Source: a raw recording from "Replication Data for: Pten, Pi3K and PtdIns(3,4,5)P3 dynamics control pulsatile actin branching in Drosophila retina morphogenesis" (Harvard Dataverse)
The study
The authors image live Drosophila retinas (pupal, inferred; exact age not recorded), comparing wild-type eyes with eyes altered for Pten, Pi3K or Rac, using reporters of junctions, F-actin, myosin II and PIP3 signalling. In general, each ommatidium has four cone cells inside two primary pigment cells, surrounded by lattice cells and bristles.

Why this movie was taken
It is one of six laser-ablation movies, three from one wild-type eye and three from one pten3 mutant eye, in which a cell-cell contact is cut so that the response of the junctions can be compared between genotypes. This is the third wild-type cut; cuts were about 2 min apart, so earlier ones may be in view from the start. Grey is alpha-Catenin::Venus, marking adherens junctions, seen face-on. One panel, single plane, 120 frames 0.5 s apart (0 to 59.5 s, from an archive note; no clock in the frames), 0.050 µm per pixel (about 29 µm across). The time and position of the cut, and any pause for it, are not recorded; it is inferred to fall in the first few seconds. Frames are cropped, smoothed and enlarged 2x at fixed contrast; frame-to-frame graininess is photon noise, and movement out of the plane cannot be followed.

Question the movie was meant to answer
After one contact is cut in a wild-type eye, do the junctions around it change position or shape, and if so, where, how far and how fast?

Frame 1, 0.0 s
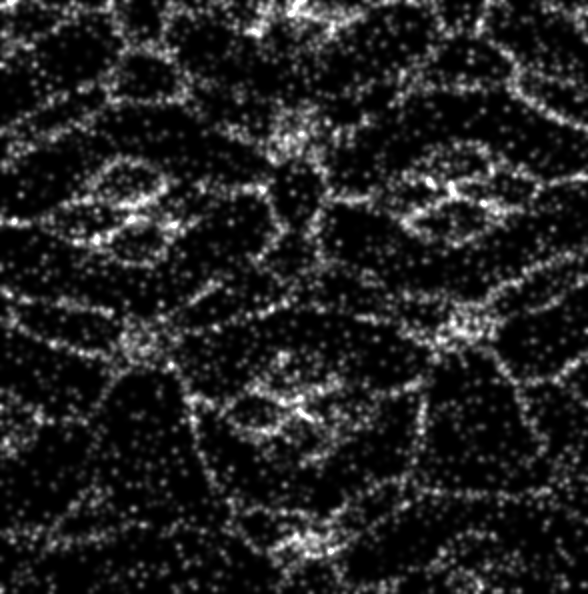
The apical surface of the retina is a sheet held together by adherens junctions, where E-cadherin binds neighbouring cells and alpha-Catenin couples it to F-actin. Actomyosin pulls on these contacts while adhesion, actin growth and the resistance of neighbouring cells oppose it; other work on this tissue shows lattice contacts pulsing between contraction and growth (PMC12848579).

Alpha-Catenin::Venus outlines three fairly complete ommatidia, two side by side and one below and between them. In each, a cone-cell cluster sits inside two large primary pigment cells, whose mutual contacts run out from either side. Between the upper pair, an oval lattice cell next to a probable bristle group tapers to a waist, where it meets a small lattice cell at the corner of the three ommatidia. At the waist the two flanking primary cells come within about 1.4 µm of each other, against about 3.2 µm at the primary-primary contacts just above.

The broad lattice spaces flanking the lower ommatidium are not an undisturbed baseline. In the two recordings of this eye made just before, each had the same pinched form until a cut at its waist, then opened to nearly 5 µm within a minute. The waist between the upper pair stayed narrow throughout the second of them, so it is the intact one here.

Cutting a contact removes its load, and fast retreat of its ends would reveal tension, though speed also depends on drag.

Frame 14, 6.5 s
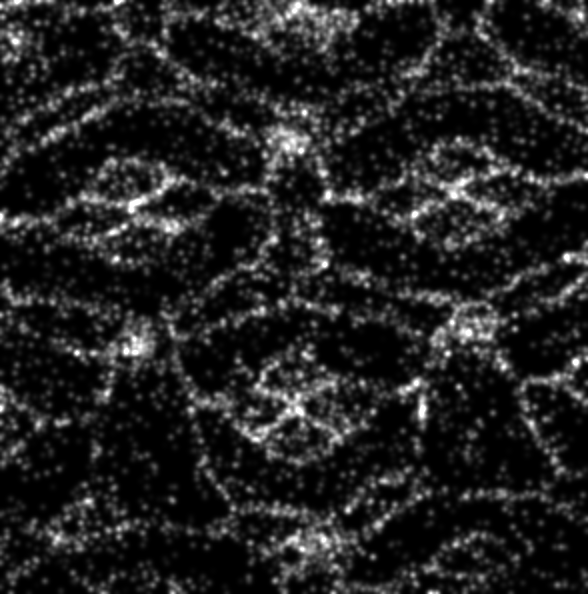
The wild-type junctional network releases tension at the waist between the upper two ommatidia, so the short lattice-lattice contact there is very probably the one cut. The primary-cell walls at its two ends stay about 1.4 µm apart until 2 s, then part. By 3-4 s they are about 1.9 µm apart, and they move little further by 6.5 s. That is about half a micron in 1.5 s or less, an average of at least 0.3 µm/s, and it suits a loaded contact relaxing quickly against drag.

The response is local. The primary-primary contacts just above stay about 3.2 µm apart, and the bristle groups and cone clusters move by less than 0.05 µm.

A spontaneous fluctuation is unlikely: this waist varied by no more than about 0.15 µm during the preceding recording, and the two earlier cuts in this eye opened the matching contact after the same delay of 2-3 s. No lasting gap or pair of loose ends appears, however, so the laser may have weakened the contact rather than removed it. The sharper cone-cell outlines in the lower ommatidium are no larger than the signal's ordinary fluctuation.

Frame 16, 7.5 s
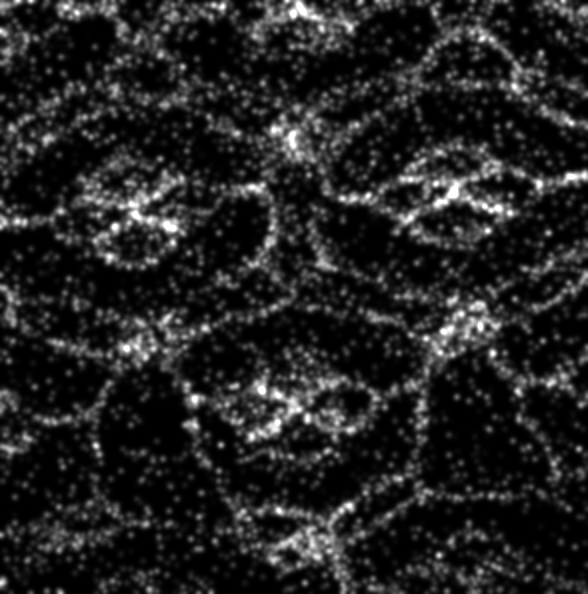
The network holds its position over this second, and the waist between the upper ommatidia does not go on widening. Its two walls still bow slightly inward, about 1.9-2 µm apart, roughly six-tenths of the spacing between the primary-primary contacts above, which have not separated.

A stop so soon after the recoil suggests that the contact's load was small or that adhesion and the neighbouring cells quickly took it up. The two earlier cuts in this eye behaved differently: their walls kept moving apart for the rest of the minute.

Beneath the waist, a short strand runs down to the lower ommatidium's primary-cell wall. It is probably part of the lower outline of the small lattice cell, where that cell meets its lattice neighbours; the same outline was there in the preceding recording, so it need not be new.

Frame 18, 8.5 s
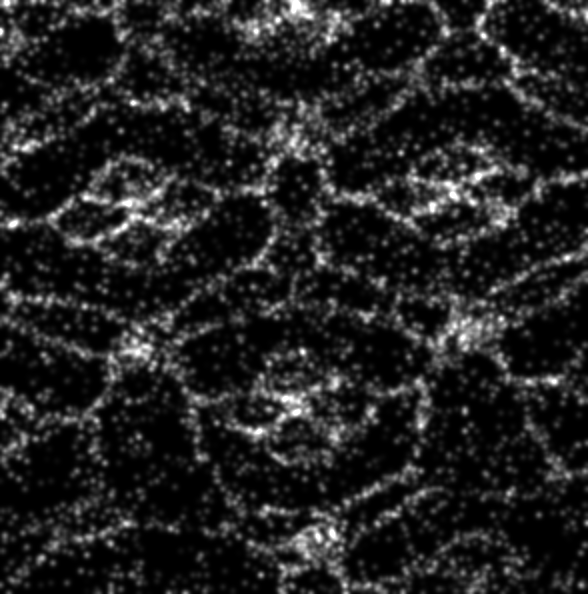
The retinal network is at or near a new force balance over this second: neither the primary-cell nor the lattice-cell contacts shift consistently. The waist between the upper ommatidia stays about 2 µm wide, so the fast part of the recoil is over.

The strand below the waist is again detectable, just over a micron long, reaching the lower ommatidium's primary-cell wall. It belongs to the small lattice cell's boundary with its lattice neighbours, was present before the cut, and shows no steady lengthening or shortening, so the recoil has not visibly remodelled it.

The cone-cell outlines and the wall segments beside the bristle groups sharpen and fade from moment to moment without moving, so sparse alpha-Catenin::Venus signal explains this better than junction remodelling. No contact parts persistently, not even at the waist, where loss of the lattice-lattice contact would leave one continuous lattice space.

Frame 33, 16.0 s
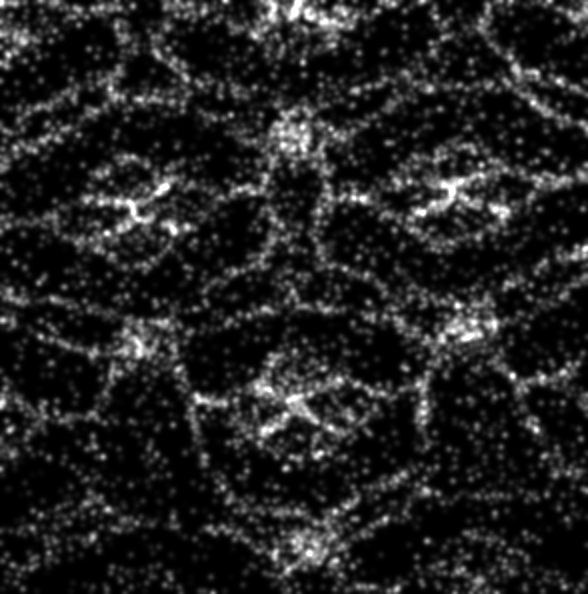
The junctional network stays close to its new force balance for these 7.5 s, with neither fast recoil nor closing back. The waist between the upper ommatidia remains about 1.9-2 µm wide, the primary-primary contacts above stay about 3.2 µm apart, and the wall shared with the lower ommatidium's primary cell holds its place. Adhesion and neighbouring cells probably hold the new shape.

Taken over this stretch, a dim line of alpha-Catenin::Venus runs across the waist, so the oval lattice cell and the small one below still meet at a contact. It is now longer than before the recoil. Either the cut relaxed it without severing it, or it resealed within seconds; the movie cannot separate these. Its disappearance from single frames is what so few photons would produce.

The cone-cone contacts again stand out at the cluster centres, but they flicker without moving, which gives no evidence of alpha-Catenin recruitment.

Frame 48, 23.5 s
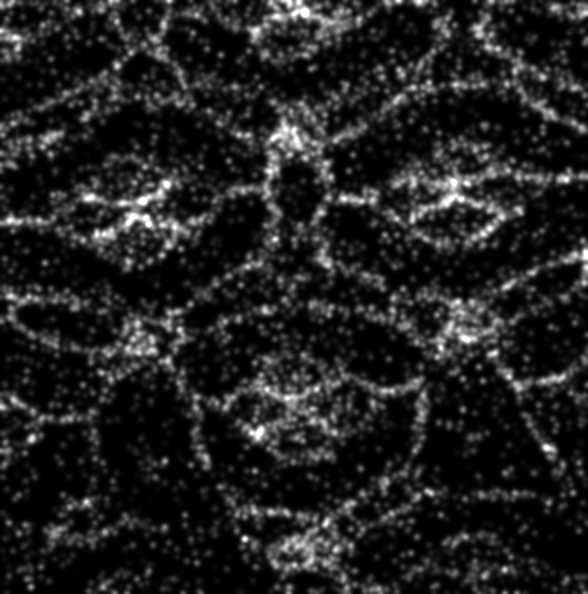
The wild-type junctional network remains close to force balance, with no further fast recoil and no drawing back together. The walls shared with the primary cells are still about 1.9 µm apart at the waist, roughly six-tenths of the spacing at the primary-primary contacts above. The corner where the lower ommatidium's primary-cell wall meets the lattice also stays put. Relaxation of a cut contact is normally fastest at first, so this plateau fits a response that ended early and released little.

Junctional signal crosses the waist in this frame, making the space above it look like a closed, rounded cell. This is the dim but persistent lattice-lattice contact rather than a new one, and it is the probable cut site. A completely severed contact should have left the two lattice spaces joined, as they became after both earlier cuts in this eye, so damage here was probably partial or quickly repaired. Changes in cone-cell outlines are no more than flicker.

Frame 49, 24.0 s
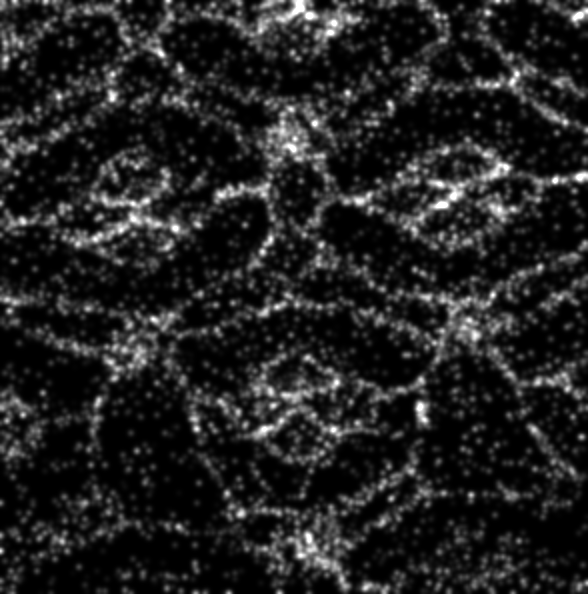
The junctional network stays at force balance over this half second, with no displacement that can be called recoil. The primary-cell contacts on both sides of the upper ommatidia and the corner where the lower ommatidium's primary contact meets the lattice hold their places, and the waist between the upper pair is no wider.

What changes is which cone-cell contacts show. In one upper cluster, the outline of the cone cell nearer the lower ommatidium fades while that of the opposite cone cell sharpens, and the lower cluster's outlines also become clearer. The junctions where these cone cells meet stay put, so the cells have not rearranged. In other epithelia junctional alpha-Catenin exchanges over tens of seconds or longer, so half a second is too short for such broad redistribution; photon noise, perhaps with slight focus drift, is likelier.

Faint signal again lies across the waist, in keeping with a lattice-lattice contact that has survived the cut or resealed.

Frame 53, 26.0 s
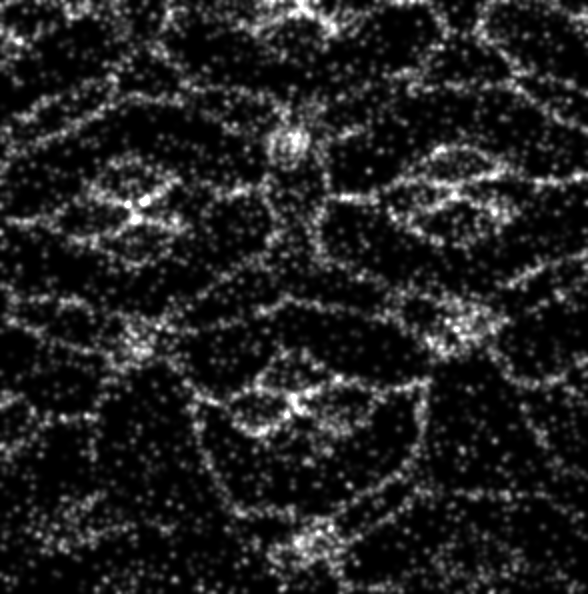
The wild-type junctional network stays at force balance over these two seconds, with no recoil and no drawing back together. The lattice walls between the upper ommatidia are still about 1.9 µm apart at the waist and 3.2 µm at the primary-primary contacts above, and the cone clusters and bristle groups hold their places.

The wall where the lattice meets the top of the lower ommatidium fades at 25.0 s, then returns along the same line by 25.5 s. A severed contact would be expected to leave a lasting gap or displaced ends, so a brief loss of detected alpha-Catenin::Venus is likelier. That ommatidium's lower primary-cell boundary is now traced almost continuously, giving no sign of a break there.

Junctional signal closes the space above the waist at 25.0 s but is indistinct now; the contact there is simply dim enough to be missed in single frames. The bright points where cone cells meet in one upper cluster appear only in this frame, too briefly to show alpha-Catenin recruitment.

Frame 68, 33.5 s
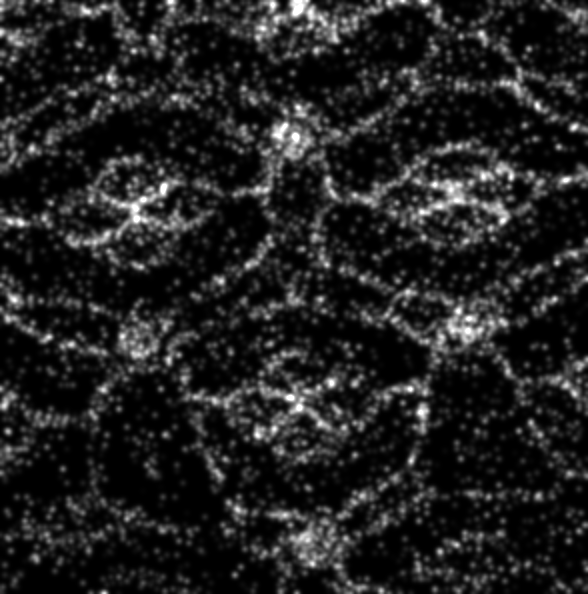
The retinal network stays near force balance through these 7.5 s, with neither renewed fast recoil nor recovery. The walls flanking the lattice between the upper ommatidia remain about 1.9 µm apart at the waist, against about 3.2 µm at the primary-primary contacts above. The upper cone clusters and the bristle groups keep their places to within about 0.1 µm, so the relaxation has held for about 30 s.

Alpha-Catenin::Venus repeatedly closes off the space above the waist, clearly at 27.0-28.5 s and again at 32.0 s, always at the same level. The lattice-lattice contact there is therefore continuous, though less than half as bright as the primary-cell walls on either side. Because it is the probable cut site, either it was only weakened or it resealed within seconds, which may be why the walls stopped so soon.

The lower ommatidium's wall breaks up now, but the pieces lie on its former line, with no retreating ends. In the upper cone clusters, outlines flicker around an unchanged four-cell arrangement, with no sign of neighbour exchange.

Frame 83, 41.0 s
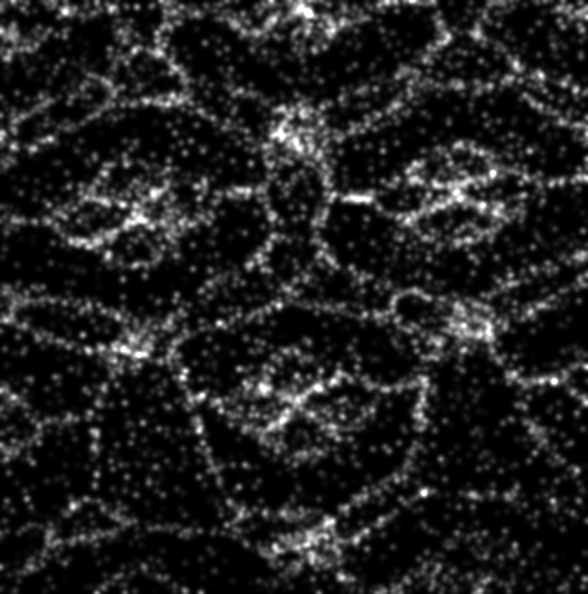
The wild-type junctional network remains near force balance for another 7.5 s. The walls beside the lattice are still about 1.9-2 µm apart at the waist and 3.2 µm apart at the primary-primary contacts above, so the early opening has not reversed. The lattice space left by the previous cut, beside the lower ommatidium, has meanwhile widened across its base from about 5.3 to 5.7 µm since the start. Relaxation from that cut, made about two minutes before this recording's own, is evidently still finishing.

The lower ommatidium's upper wall, fragmented at 33.5 s, is now nearly continuous along the same line, so that break was lost signal rather than damage. The space above the waist is again closed off, and beneath it faint walls converge on the lower primary cell, outlining the small lattice cell where the three ommatidia meet. It is probably a tertiary pigment cell, since these alternate with bristle groups at the lattice corners (PMC10690107).

A primary-primary contact is about a quarter brighter in this frame without shortening or moving its ends. One frame cannot show alpha-Catenin recruitment or raised tension.

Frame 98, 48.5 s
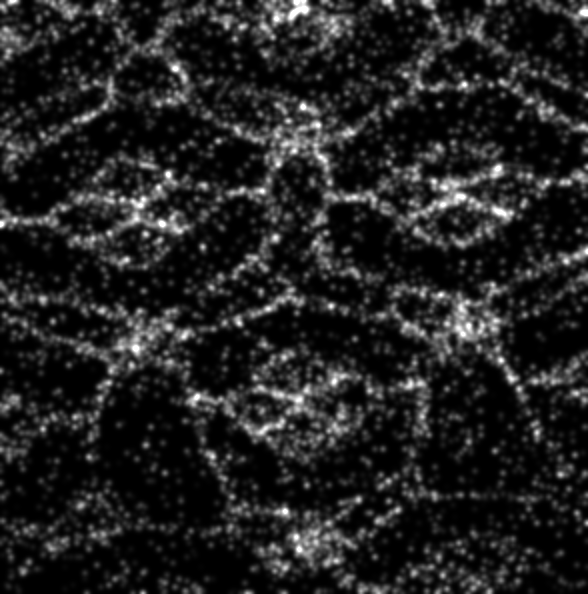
The wild-type junctional network shows no late recoil or recovery over another 7.5 s, only slow creep. The lattice walls between the upper ommatidia are about 2 µm apart at the waist, perhaps 0.1 µm more than at 30 s, with the primary-primary contacts above unchanged at 3.2 µm. The lower ommatidium's cone cluster has crept 0.15 µm or so toward the upper lattice since the start, while the upper clusters have moved under 0.1 µm. Residual relaxation around the earlier cuts could explain this.

The primary-primary contact that brightened at 41.0 s is back to an ordinary level by 42.0 s, with no change in its end positions. Lasting alpha-Catenin recruitment would not be expected to vanish so fast, so chance signal is likelier.

Junctional signal crosses the waist again at 45.0 and 47.0 s but is weak at 43.5 and 46.0 s, in keeping with a dim, continuous lattice-lattice contact. At 47.0 s one lattice wall seems to bend inward there, but it is back on its former line by 48.5 s. The lower ommatidium's upper wall now peaks slightly where the lattice meets it, by no more than flicker.

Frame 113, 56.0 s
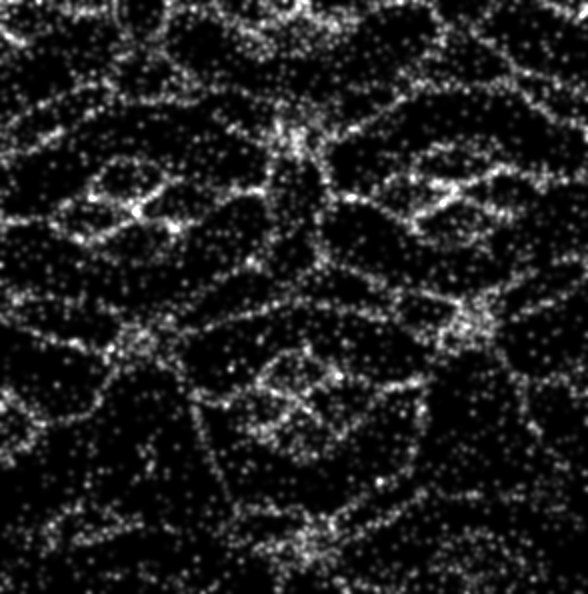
The wild-type junctional network stays near force balance for these 7.5 s, with no fast recoil or closing back. The lattice walls between the upper ommatidia are now about 2.1 µm apart at the waist and still 3.2 µm apart at the primary-primary contacts above. The quick opening at 2-4 s has thus been kept for about 50 s, with at most 0.2 µm of slow creep added.

The slight peak in the lower ommatidium's upper wall at 48.5 s is now a smooth arch, so it marked no lasting pull. Above that wall, faint strands again converge from both lattice walls, one at 51.0 s and the other now. They are the sides of the small lattice cell where the three ommatidia meet, which has kept its shape apart from a slight broadening, so the recoil stayed close to its one contact at the waist.

All three cone clusters show the same four-cell arrangement; their clearer outlines now are probably signal fluctuation or slight focus drift. The waist contact never parts visibly, so the movement shows that it was under tension but not how completely it was cut.

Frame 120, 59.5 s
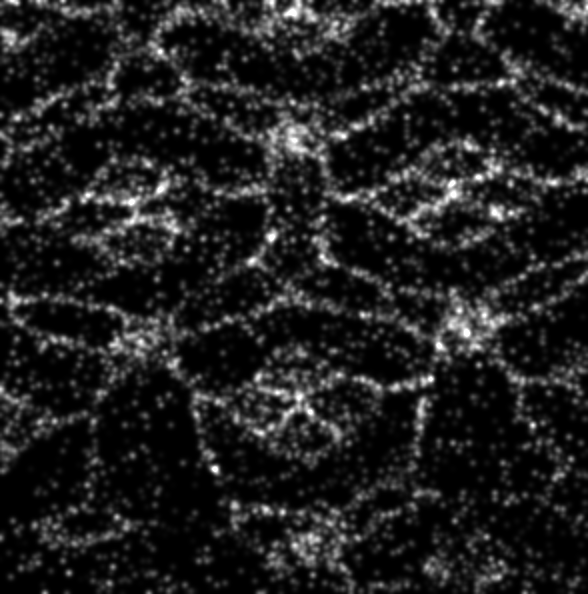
The wild-type junctional network ends the record near force balance, with no late recoil or closing back. The lattice walls between the upper ommatidia lie about 2.1 µm apart at the waist and 3.2 µm at the primary-primary contacts above, and all three cone clusters keep their four-cell arrangement.

Junctional signal again closes the space above the waist at 57.0-58.0 s and 59.0 s. Below it, strands from both lattice walls converge on the lower ommatidium's wall, completing the outline of the small lattice cell. The lattice cells therefore remain separate, joined by short, dim contacts.

Over the minute, the main response is a widening of the waist by about half a micron between 2 and 4 s, followed by a plateau with about 0.2 µm of creep. Its speed, place and timing fit recoil from a cut at this lattice-lattice contact, and the waist was stable for a minute in the preceding recording, so spontaneous fluctuation is much less likely. The recoil is small beside the earlier cuts in this eye, which opened matching contacts to almost 5 µm. Partial damage, rapid repair or tension already relieved by those cuts could each explain that.

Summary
Adherens junctions hold the retina's apical surface together: alpha-Catenin links E-cadherin to F-actin, and contact shape reflects actomyosin pull balanced against adhesion, protrusion and neighbour resistance. Here, three fairly complete ommatidia each keep four cone cells inside two primary pigment cells, separated by lattice cells and probable bristle groups.

The main change is local. Between the upper ommatidia, an oval lattice cell and a small one meet at a waist. The primary-cell walls at its ends lie about 1.4 µm apart until 2 s, then part to about 1.9 µm by 3-4 s and 2.1 µm by the end, while the primary-primary contacts just above stay 3.2 µm apart.

A dim lattice-lattice contact spans the waist throughout the plateau and flickers only as photon noise would. No lasting alpha-Catenin recruitment was found. The two broad lattice spaces beside the lower ommatidium were opened by the earlier cuts in this eye.

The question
Yes, the junctions move, but little and close to the probable cut. The waist opens by about half a micron in 1.5 s or less, starting between 2 and 2.5 s, an average of at least 0.3 µm/s. It then holds, with about 0.2 µm of creep and no closure. The cut itself is not seen. Its site is inferred because the opening is abrupt, because this waist varied by no more than about 0.15 µm in the preceding recording, and because the two earlier cuts opened the matching contact at the same delay. The contact was therefore probably under tension.

Elsewhere, movement is slow and small: the base of the lattice space left by the second cut widens from about 5.3 to 5.8 µm, and the lower cone cluster shifts about 0.2 µm toward the upper lattice. Residual relaxation from earlier cuts could explain both. One wild-type movie says nothing about pten3.

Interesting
1. This cut released far less movement than the earlier two, which opened matching contacts from about 1.2-1.5 to 4.7-5.0 µm in a minute, leaving no visible contact across the space. Here the contact persists. Partial damage, fast resealing, or tension already relieved by two nearby cuts could explain this; confidence in the difference is high, in any cause low. Repeating the cut first in a fresh eye, at graded laser power, would separate them.

2. Short lattice-lattice contacts, at the waist and below it, are less than half as bright as walls shared with primary cells, and dimmer still than cone-cone contacts. They may hold less cadherin-catenin complex and so remodel more easily. Confidence is moderate, because tilt or focus could dim them and the laser could have bleached the waist. Z-stacks with tagged E-cadherin and alpha-Catenin, plus FRAP, would test this.

3. The small cell at the corner of the three ommatidia is probably a tertiary pigment cell and the oval one a secondary, since tertiary cells alternate with bristle groups at lattice corners (PMC10690107). All three cuts in this eye apparently hit the contact between such a pair. Junctions between lattice cells contract and grow in pulses (PMC12848579), so tension may depend on phase. Imaging myosin II just before each cut would test that.

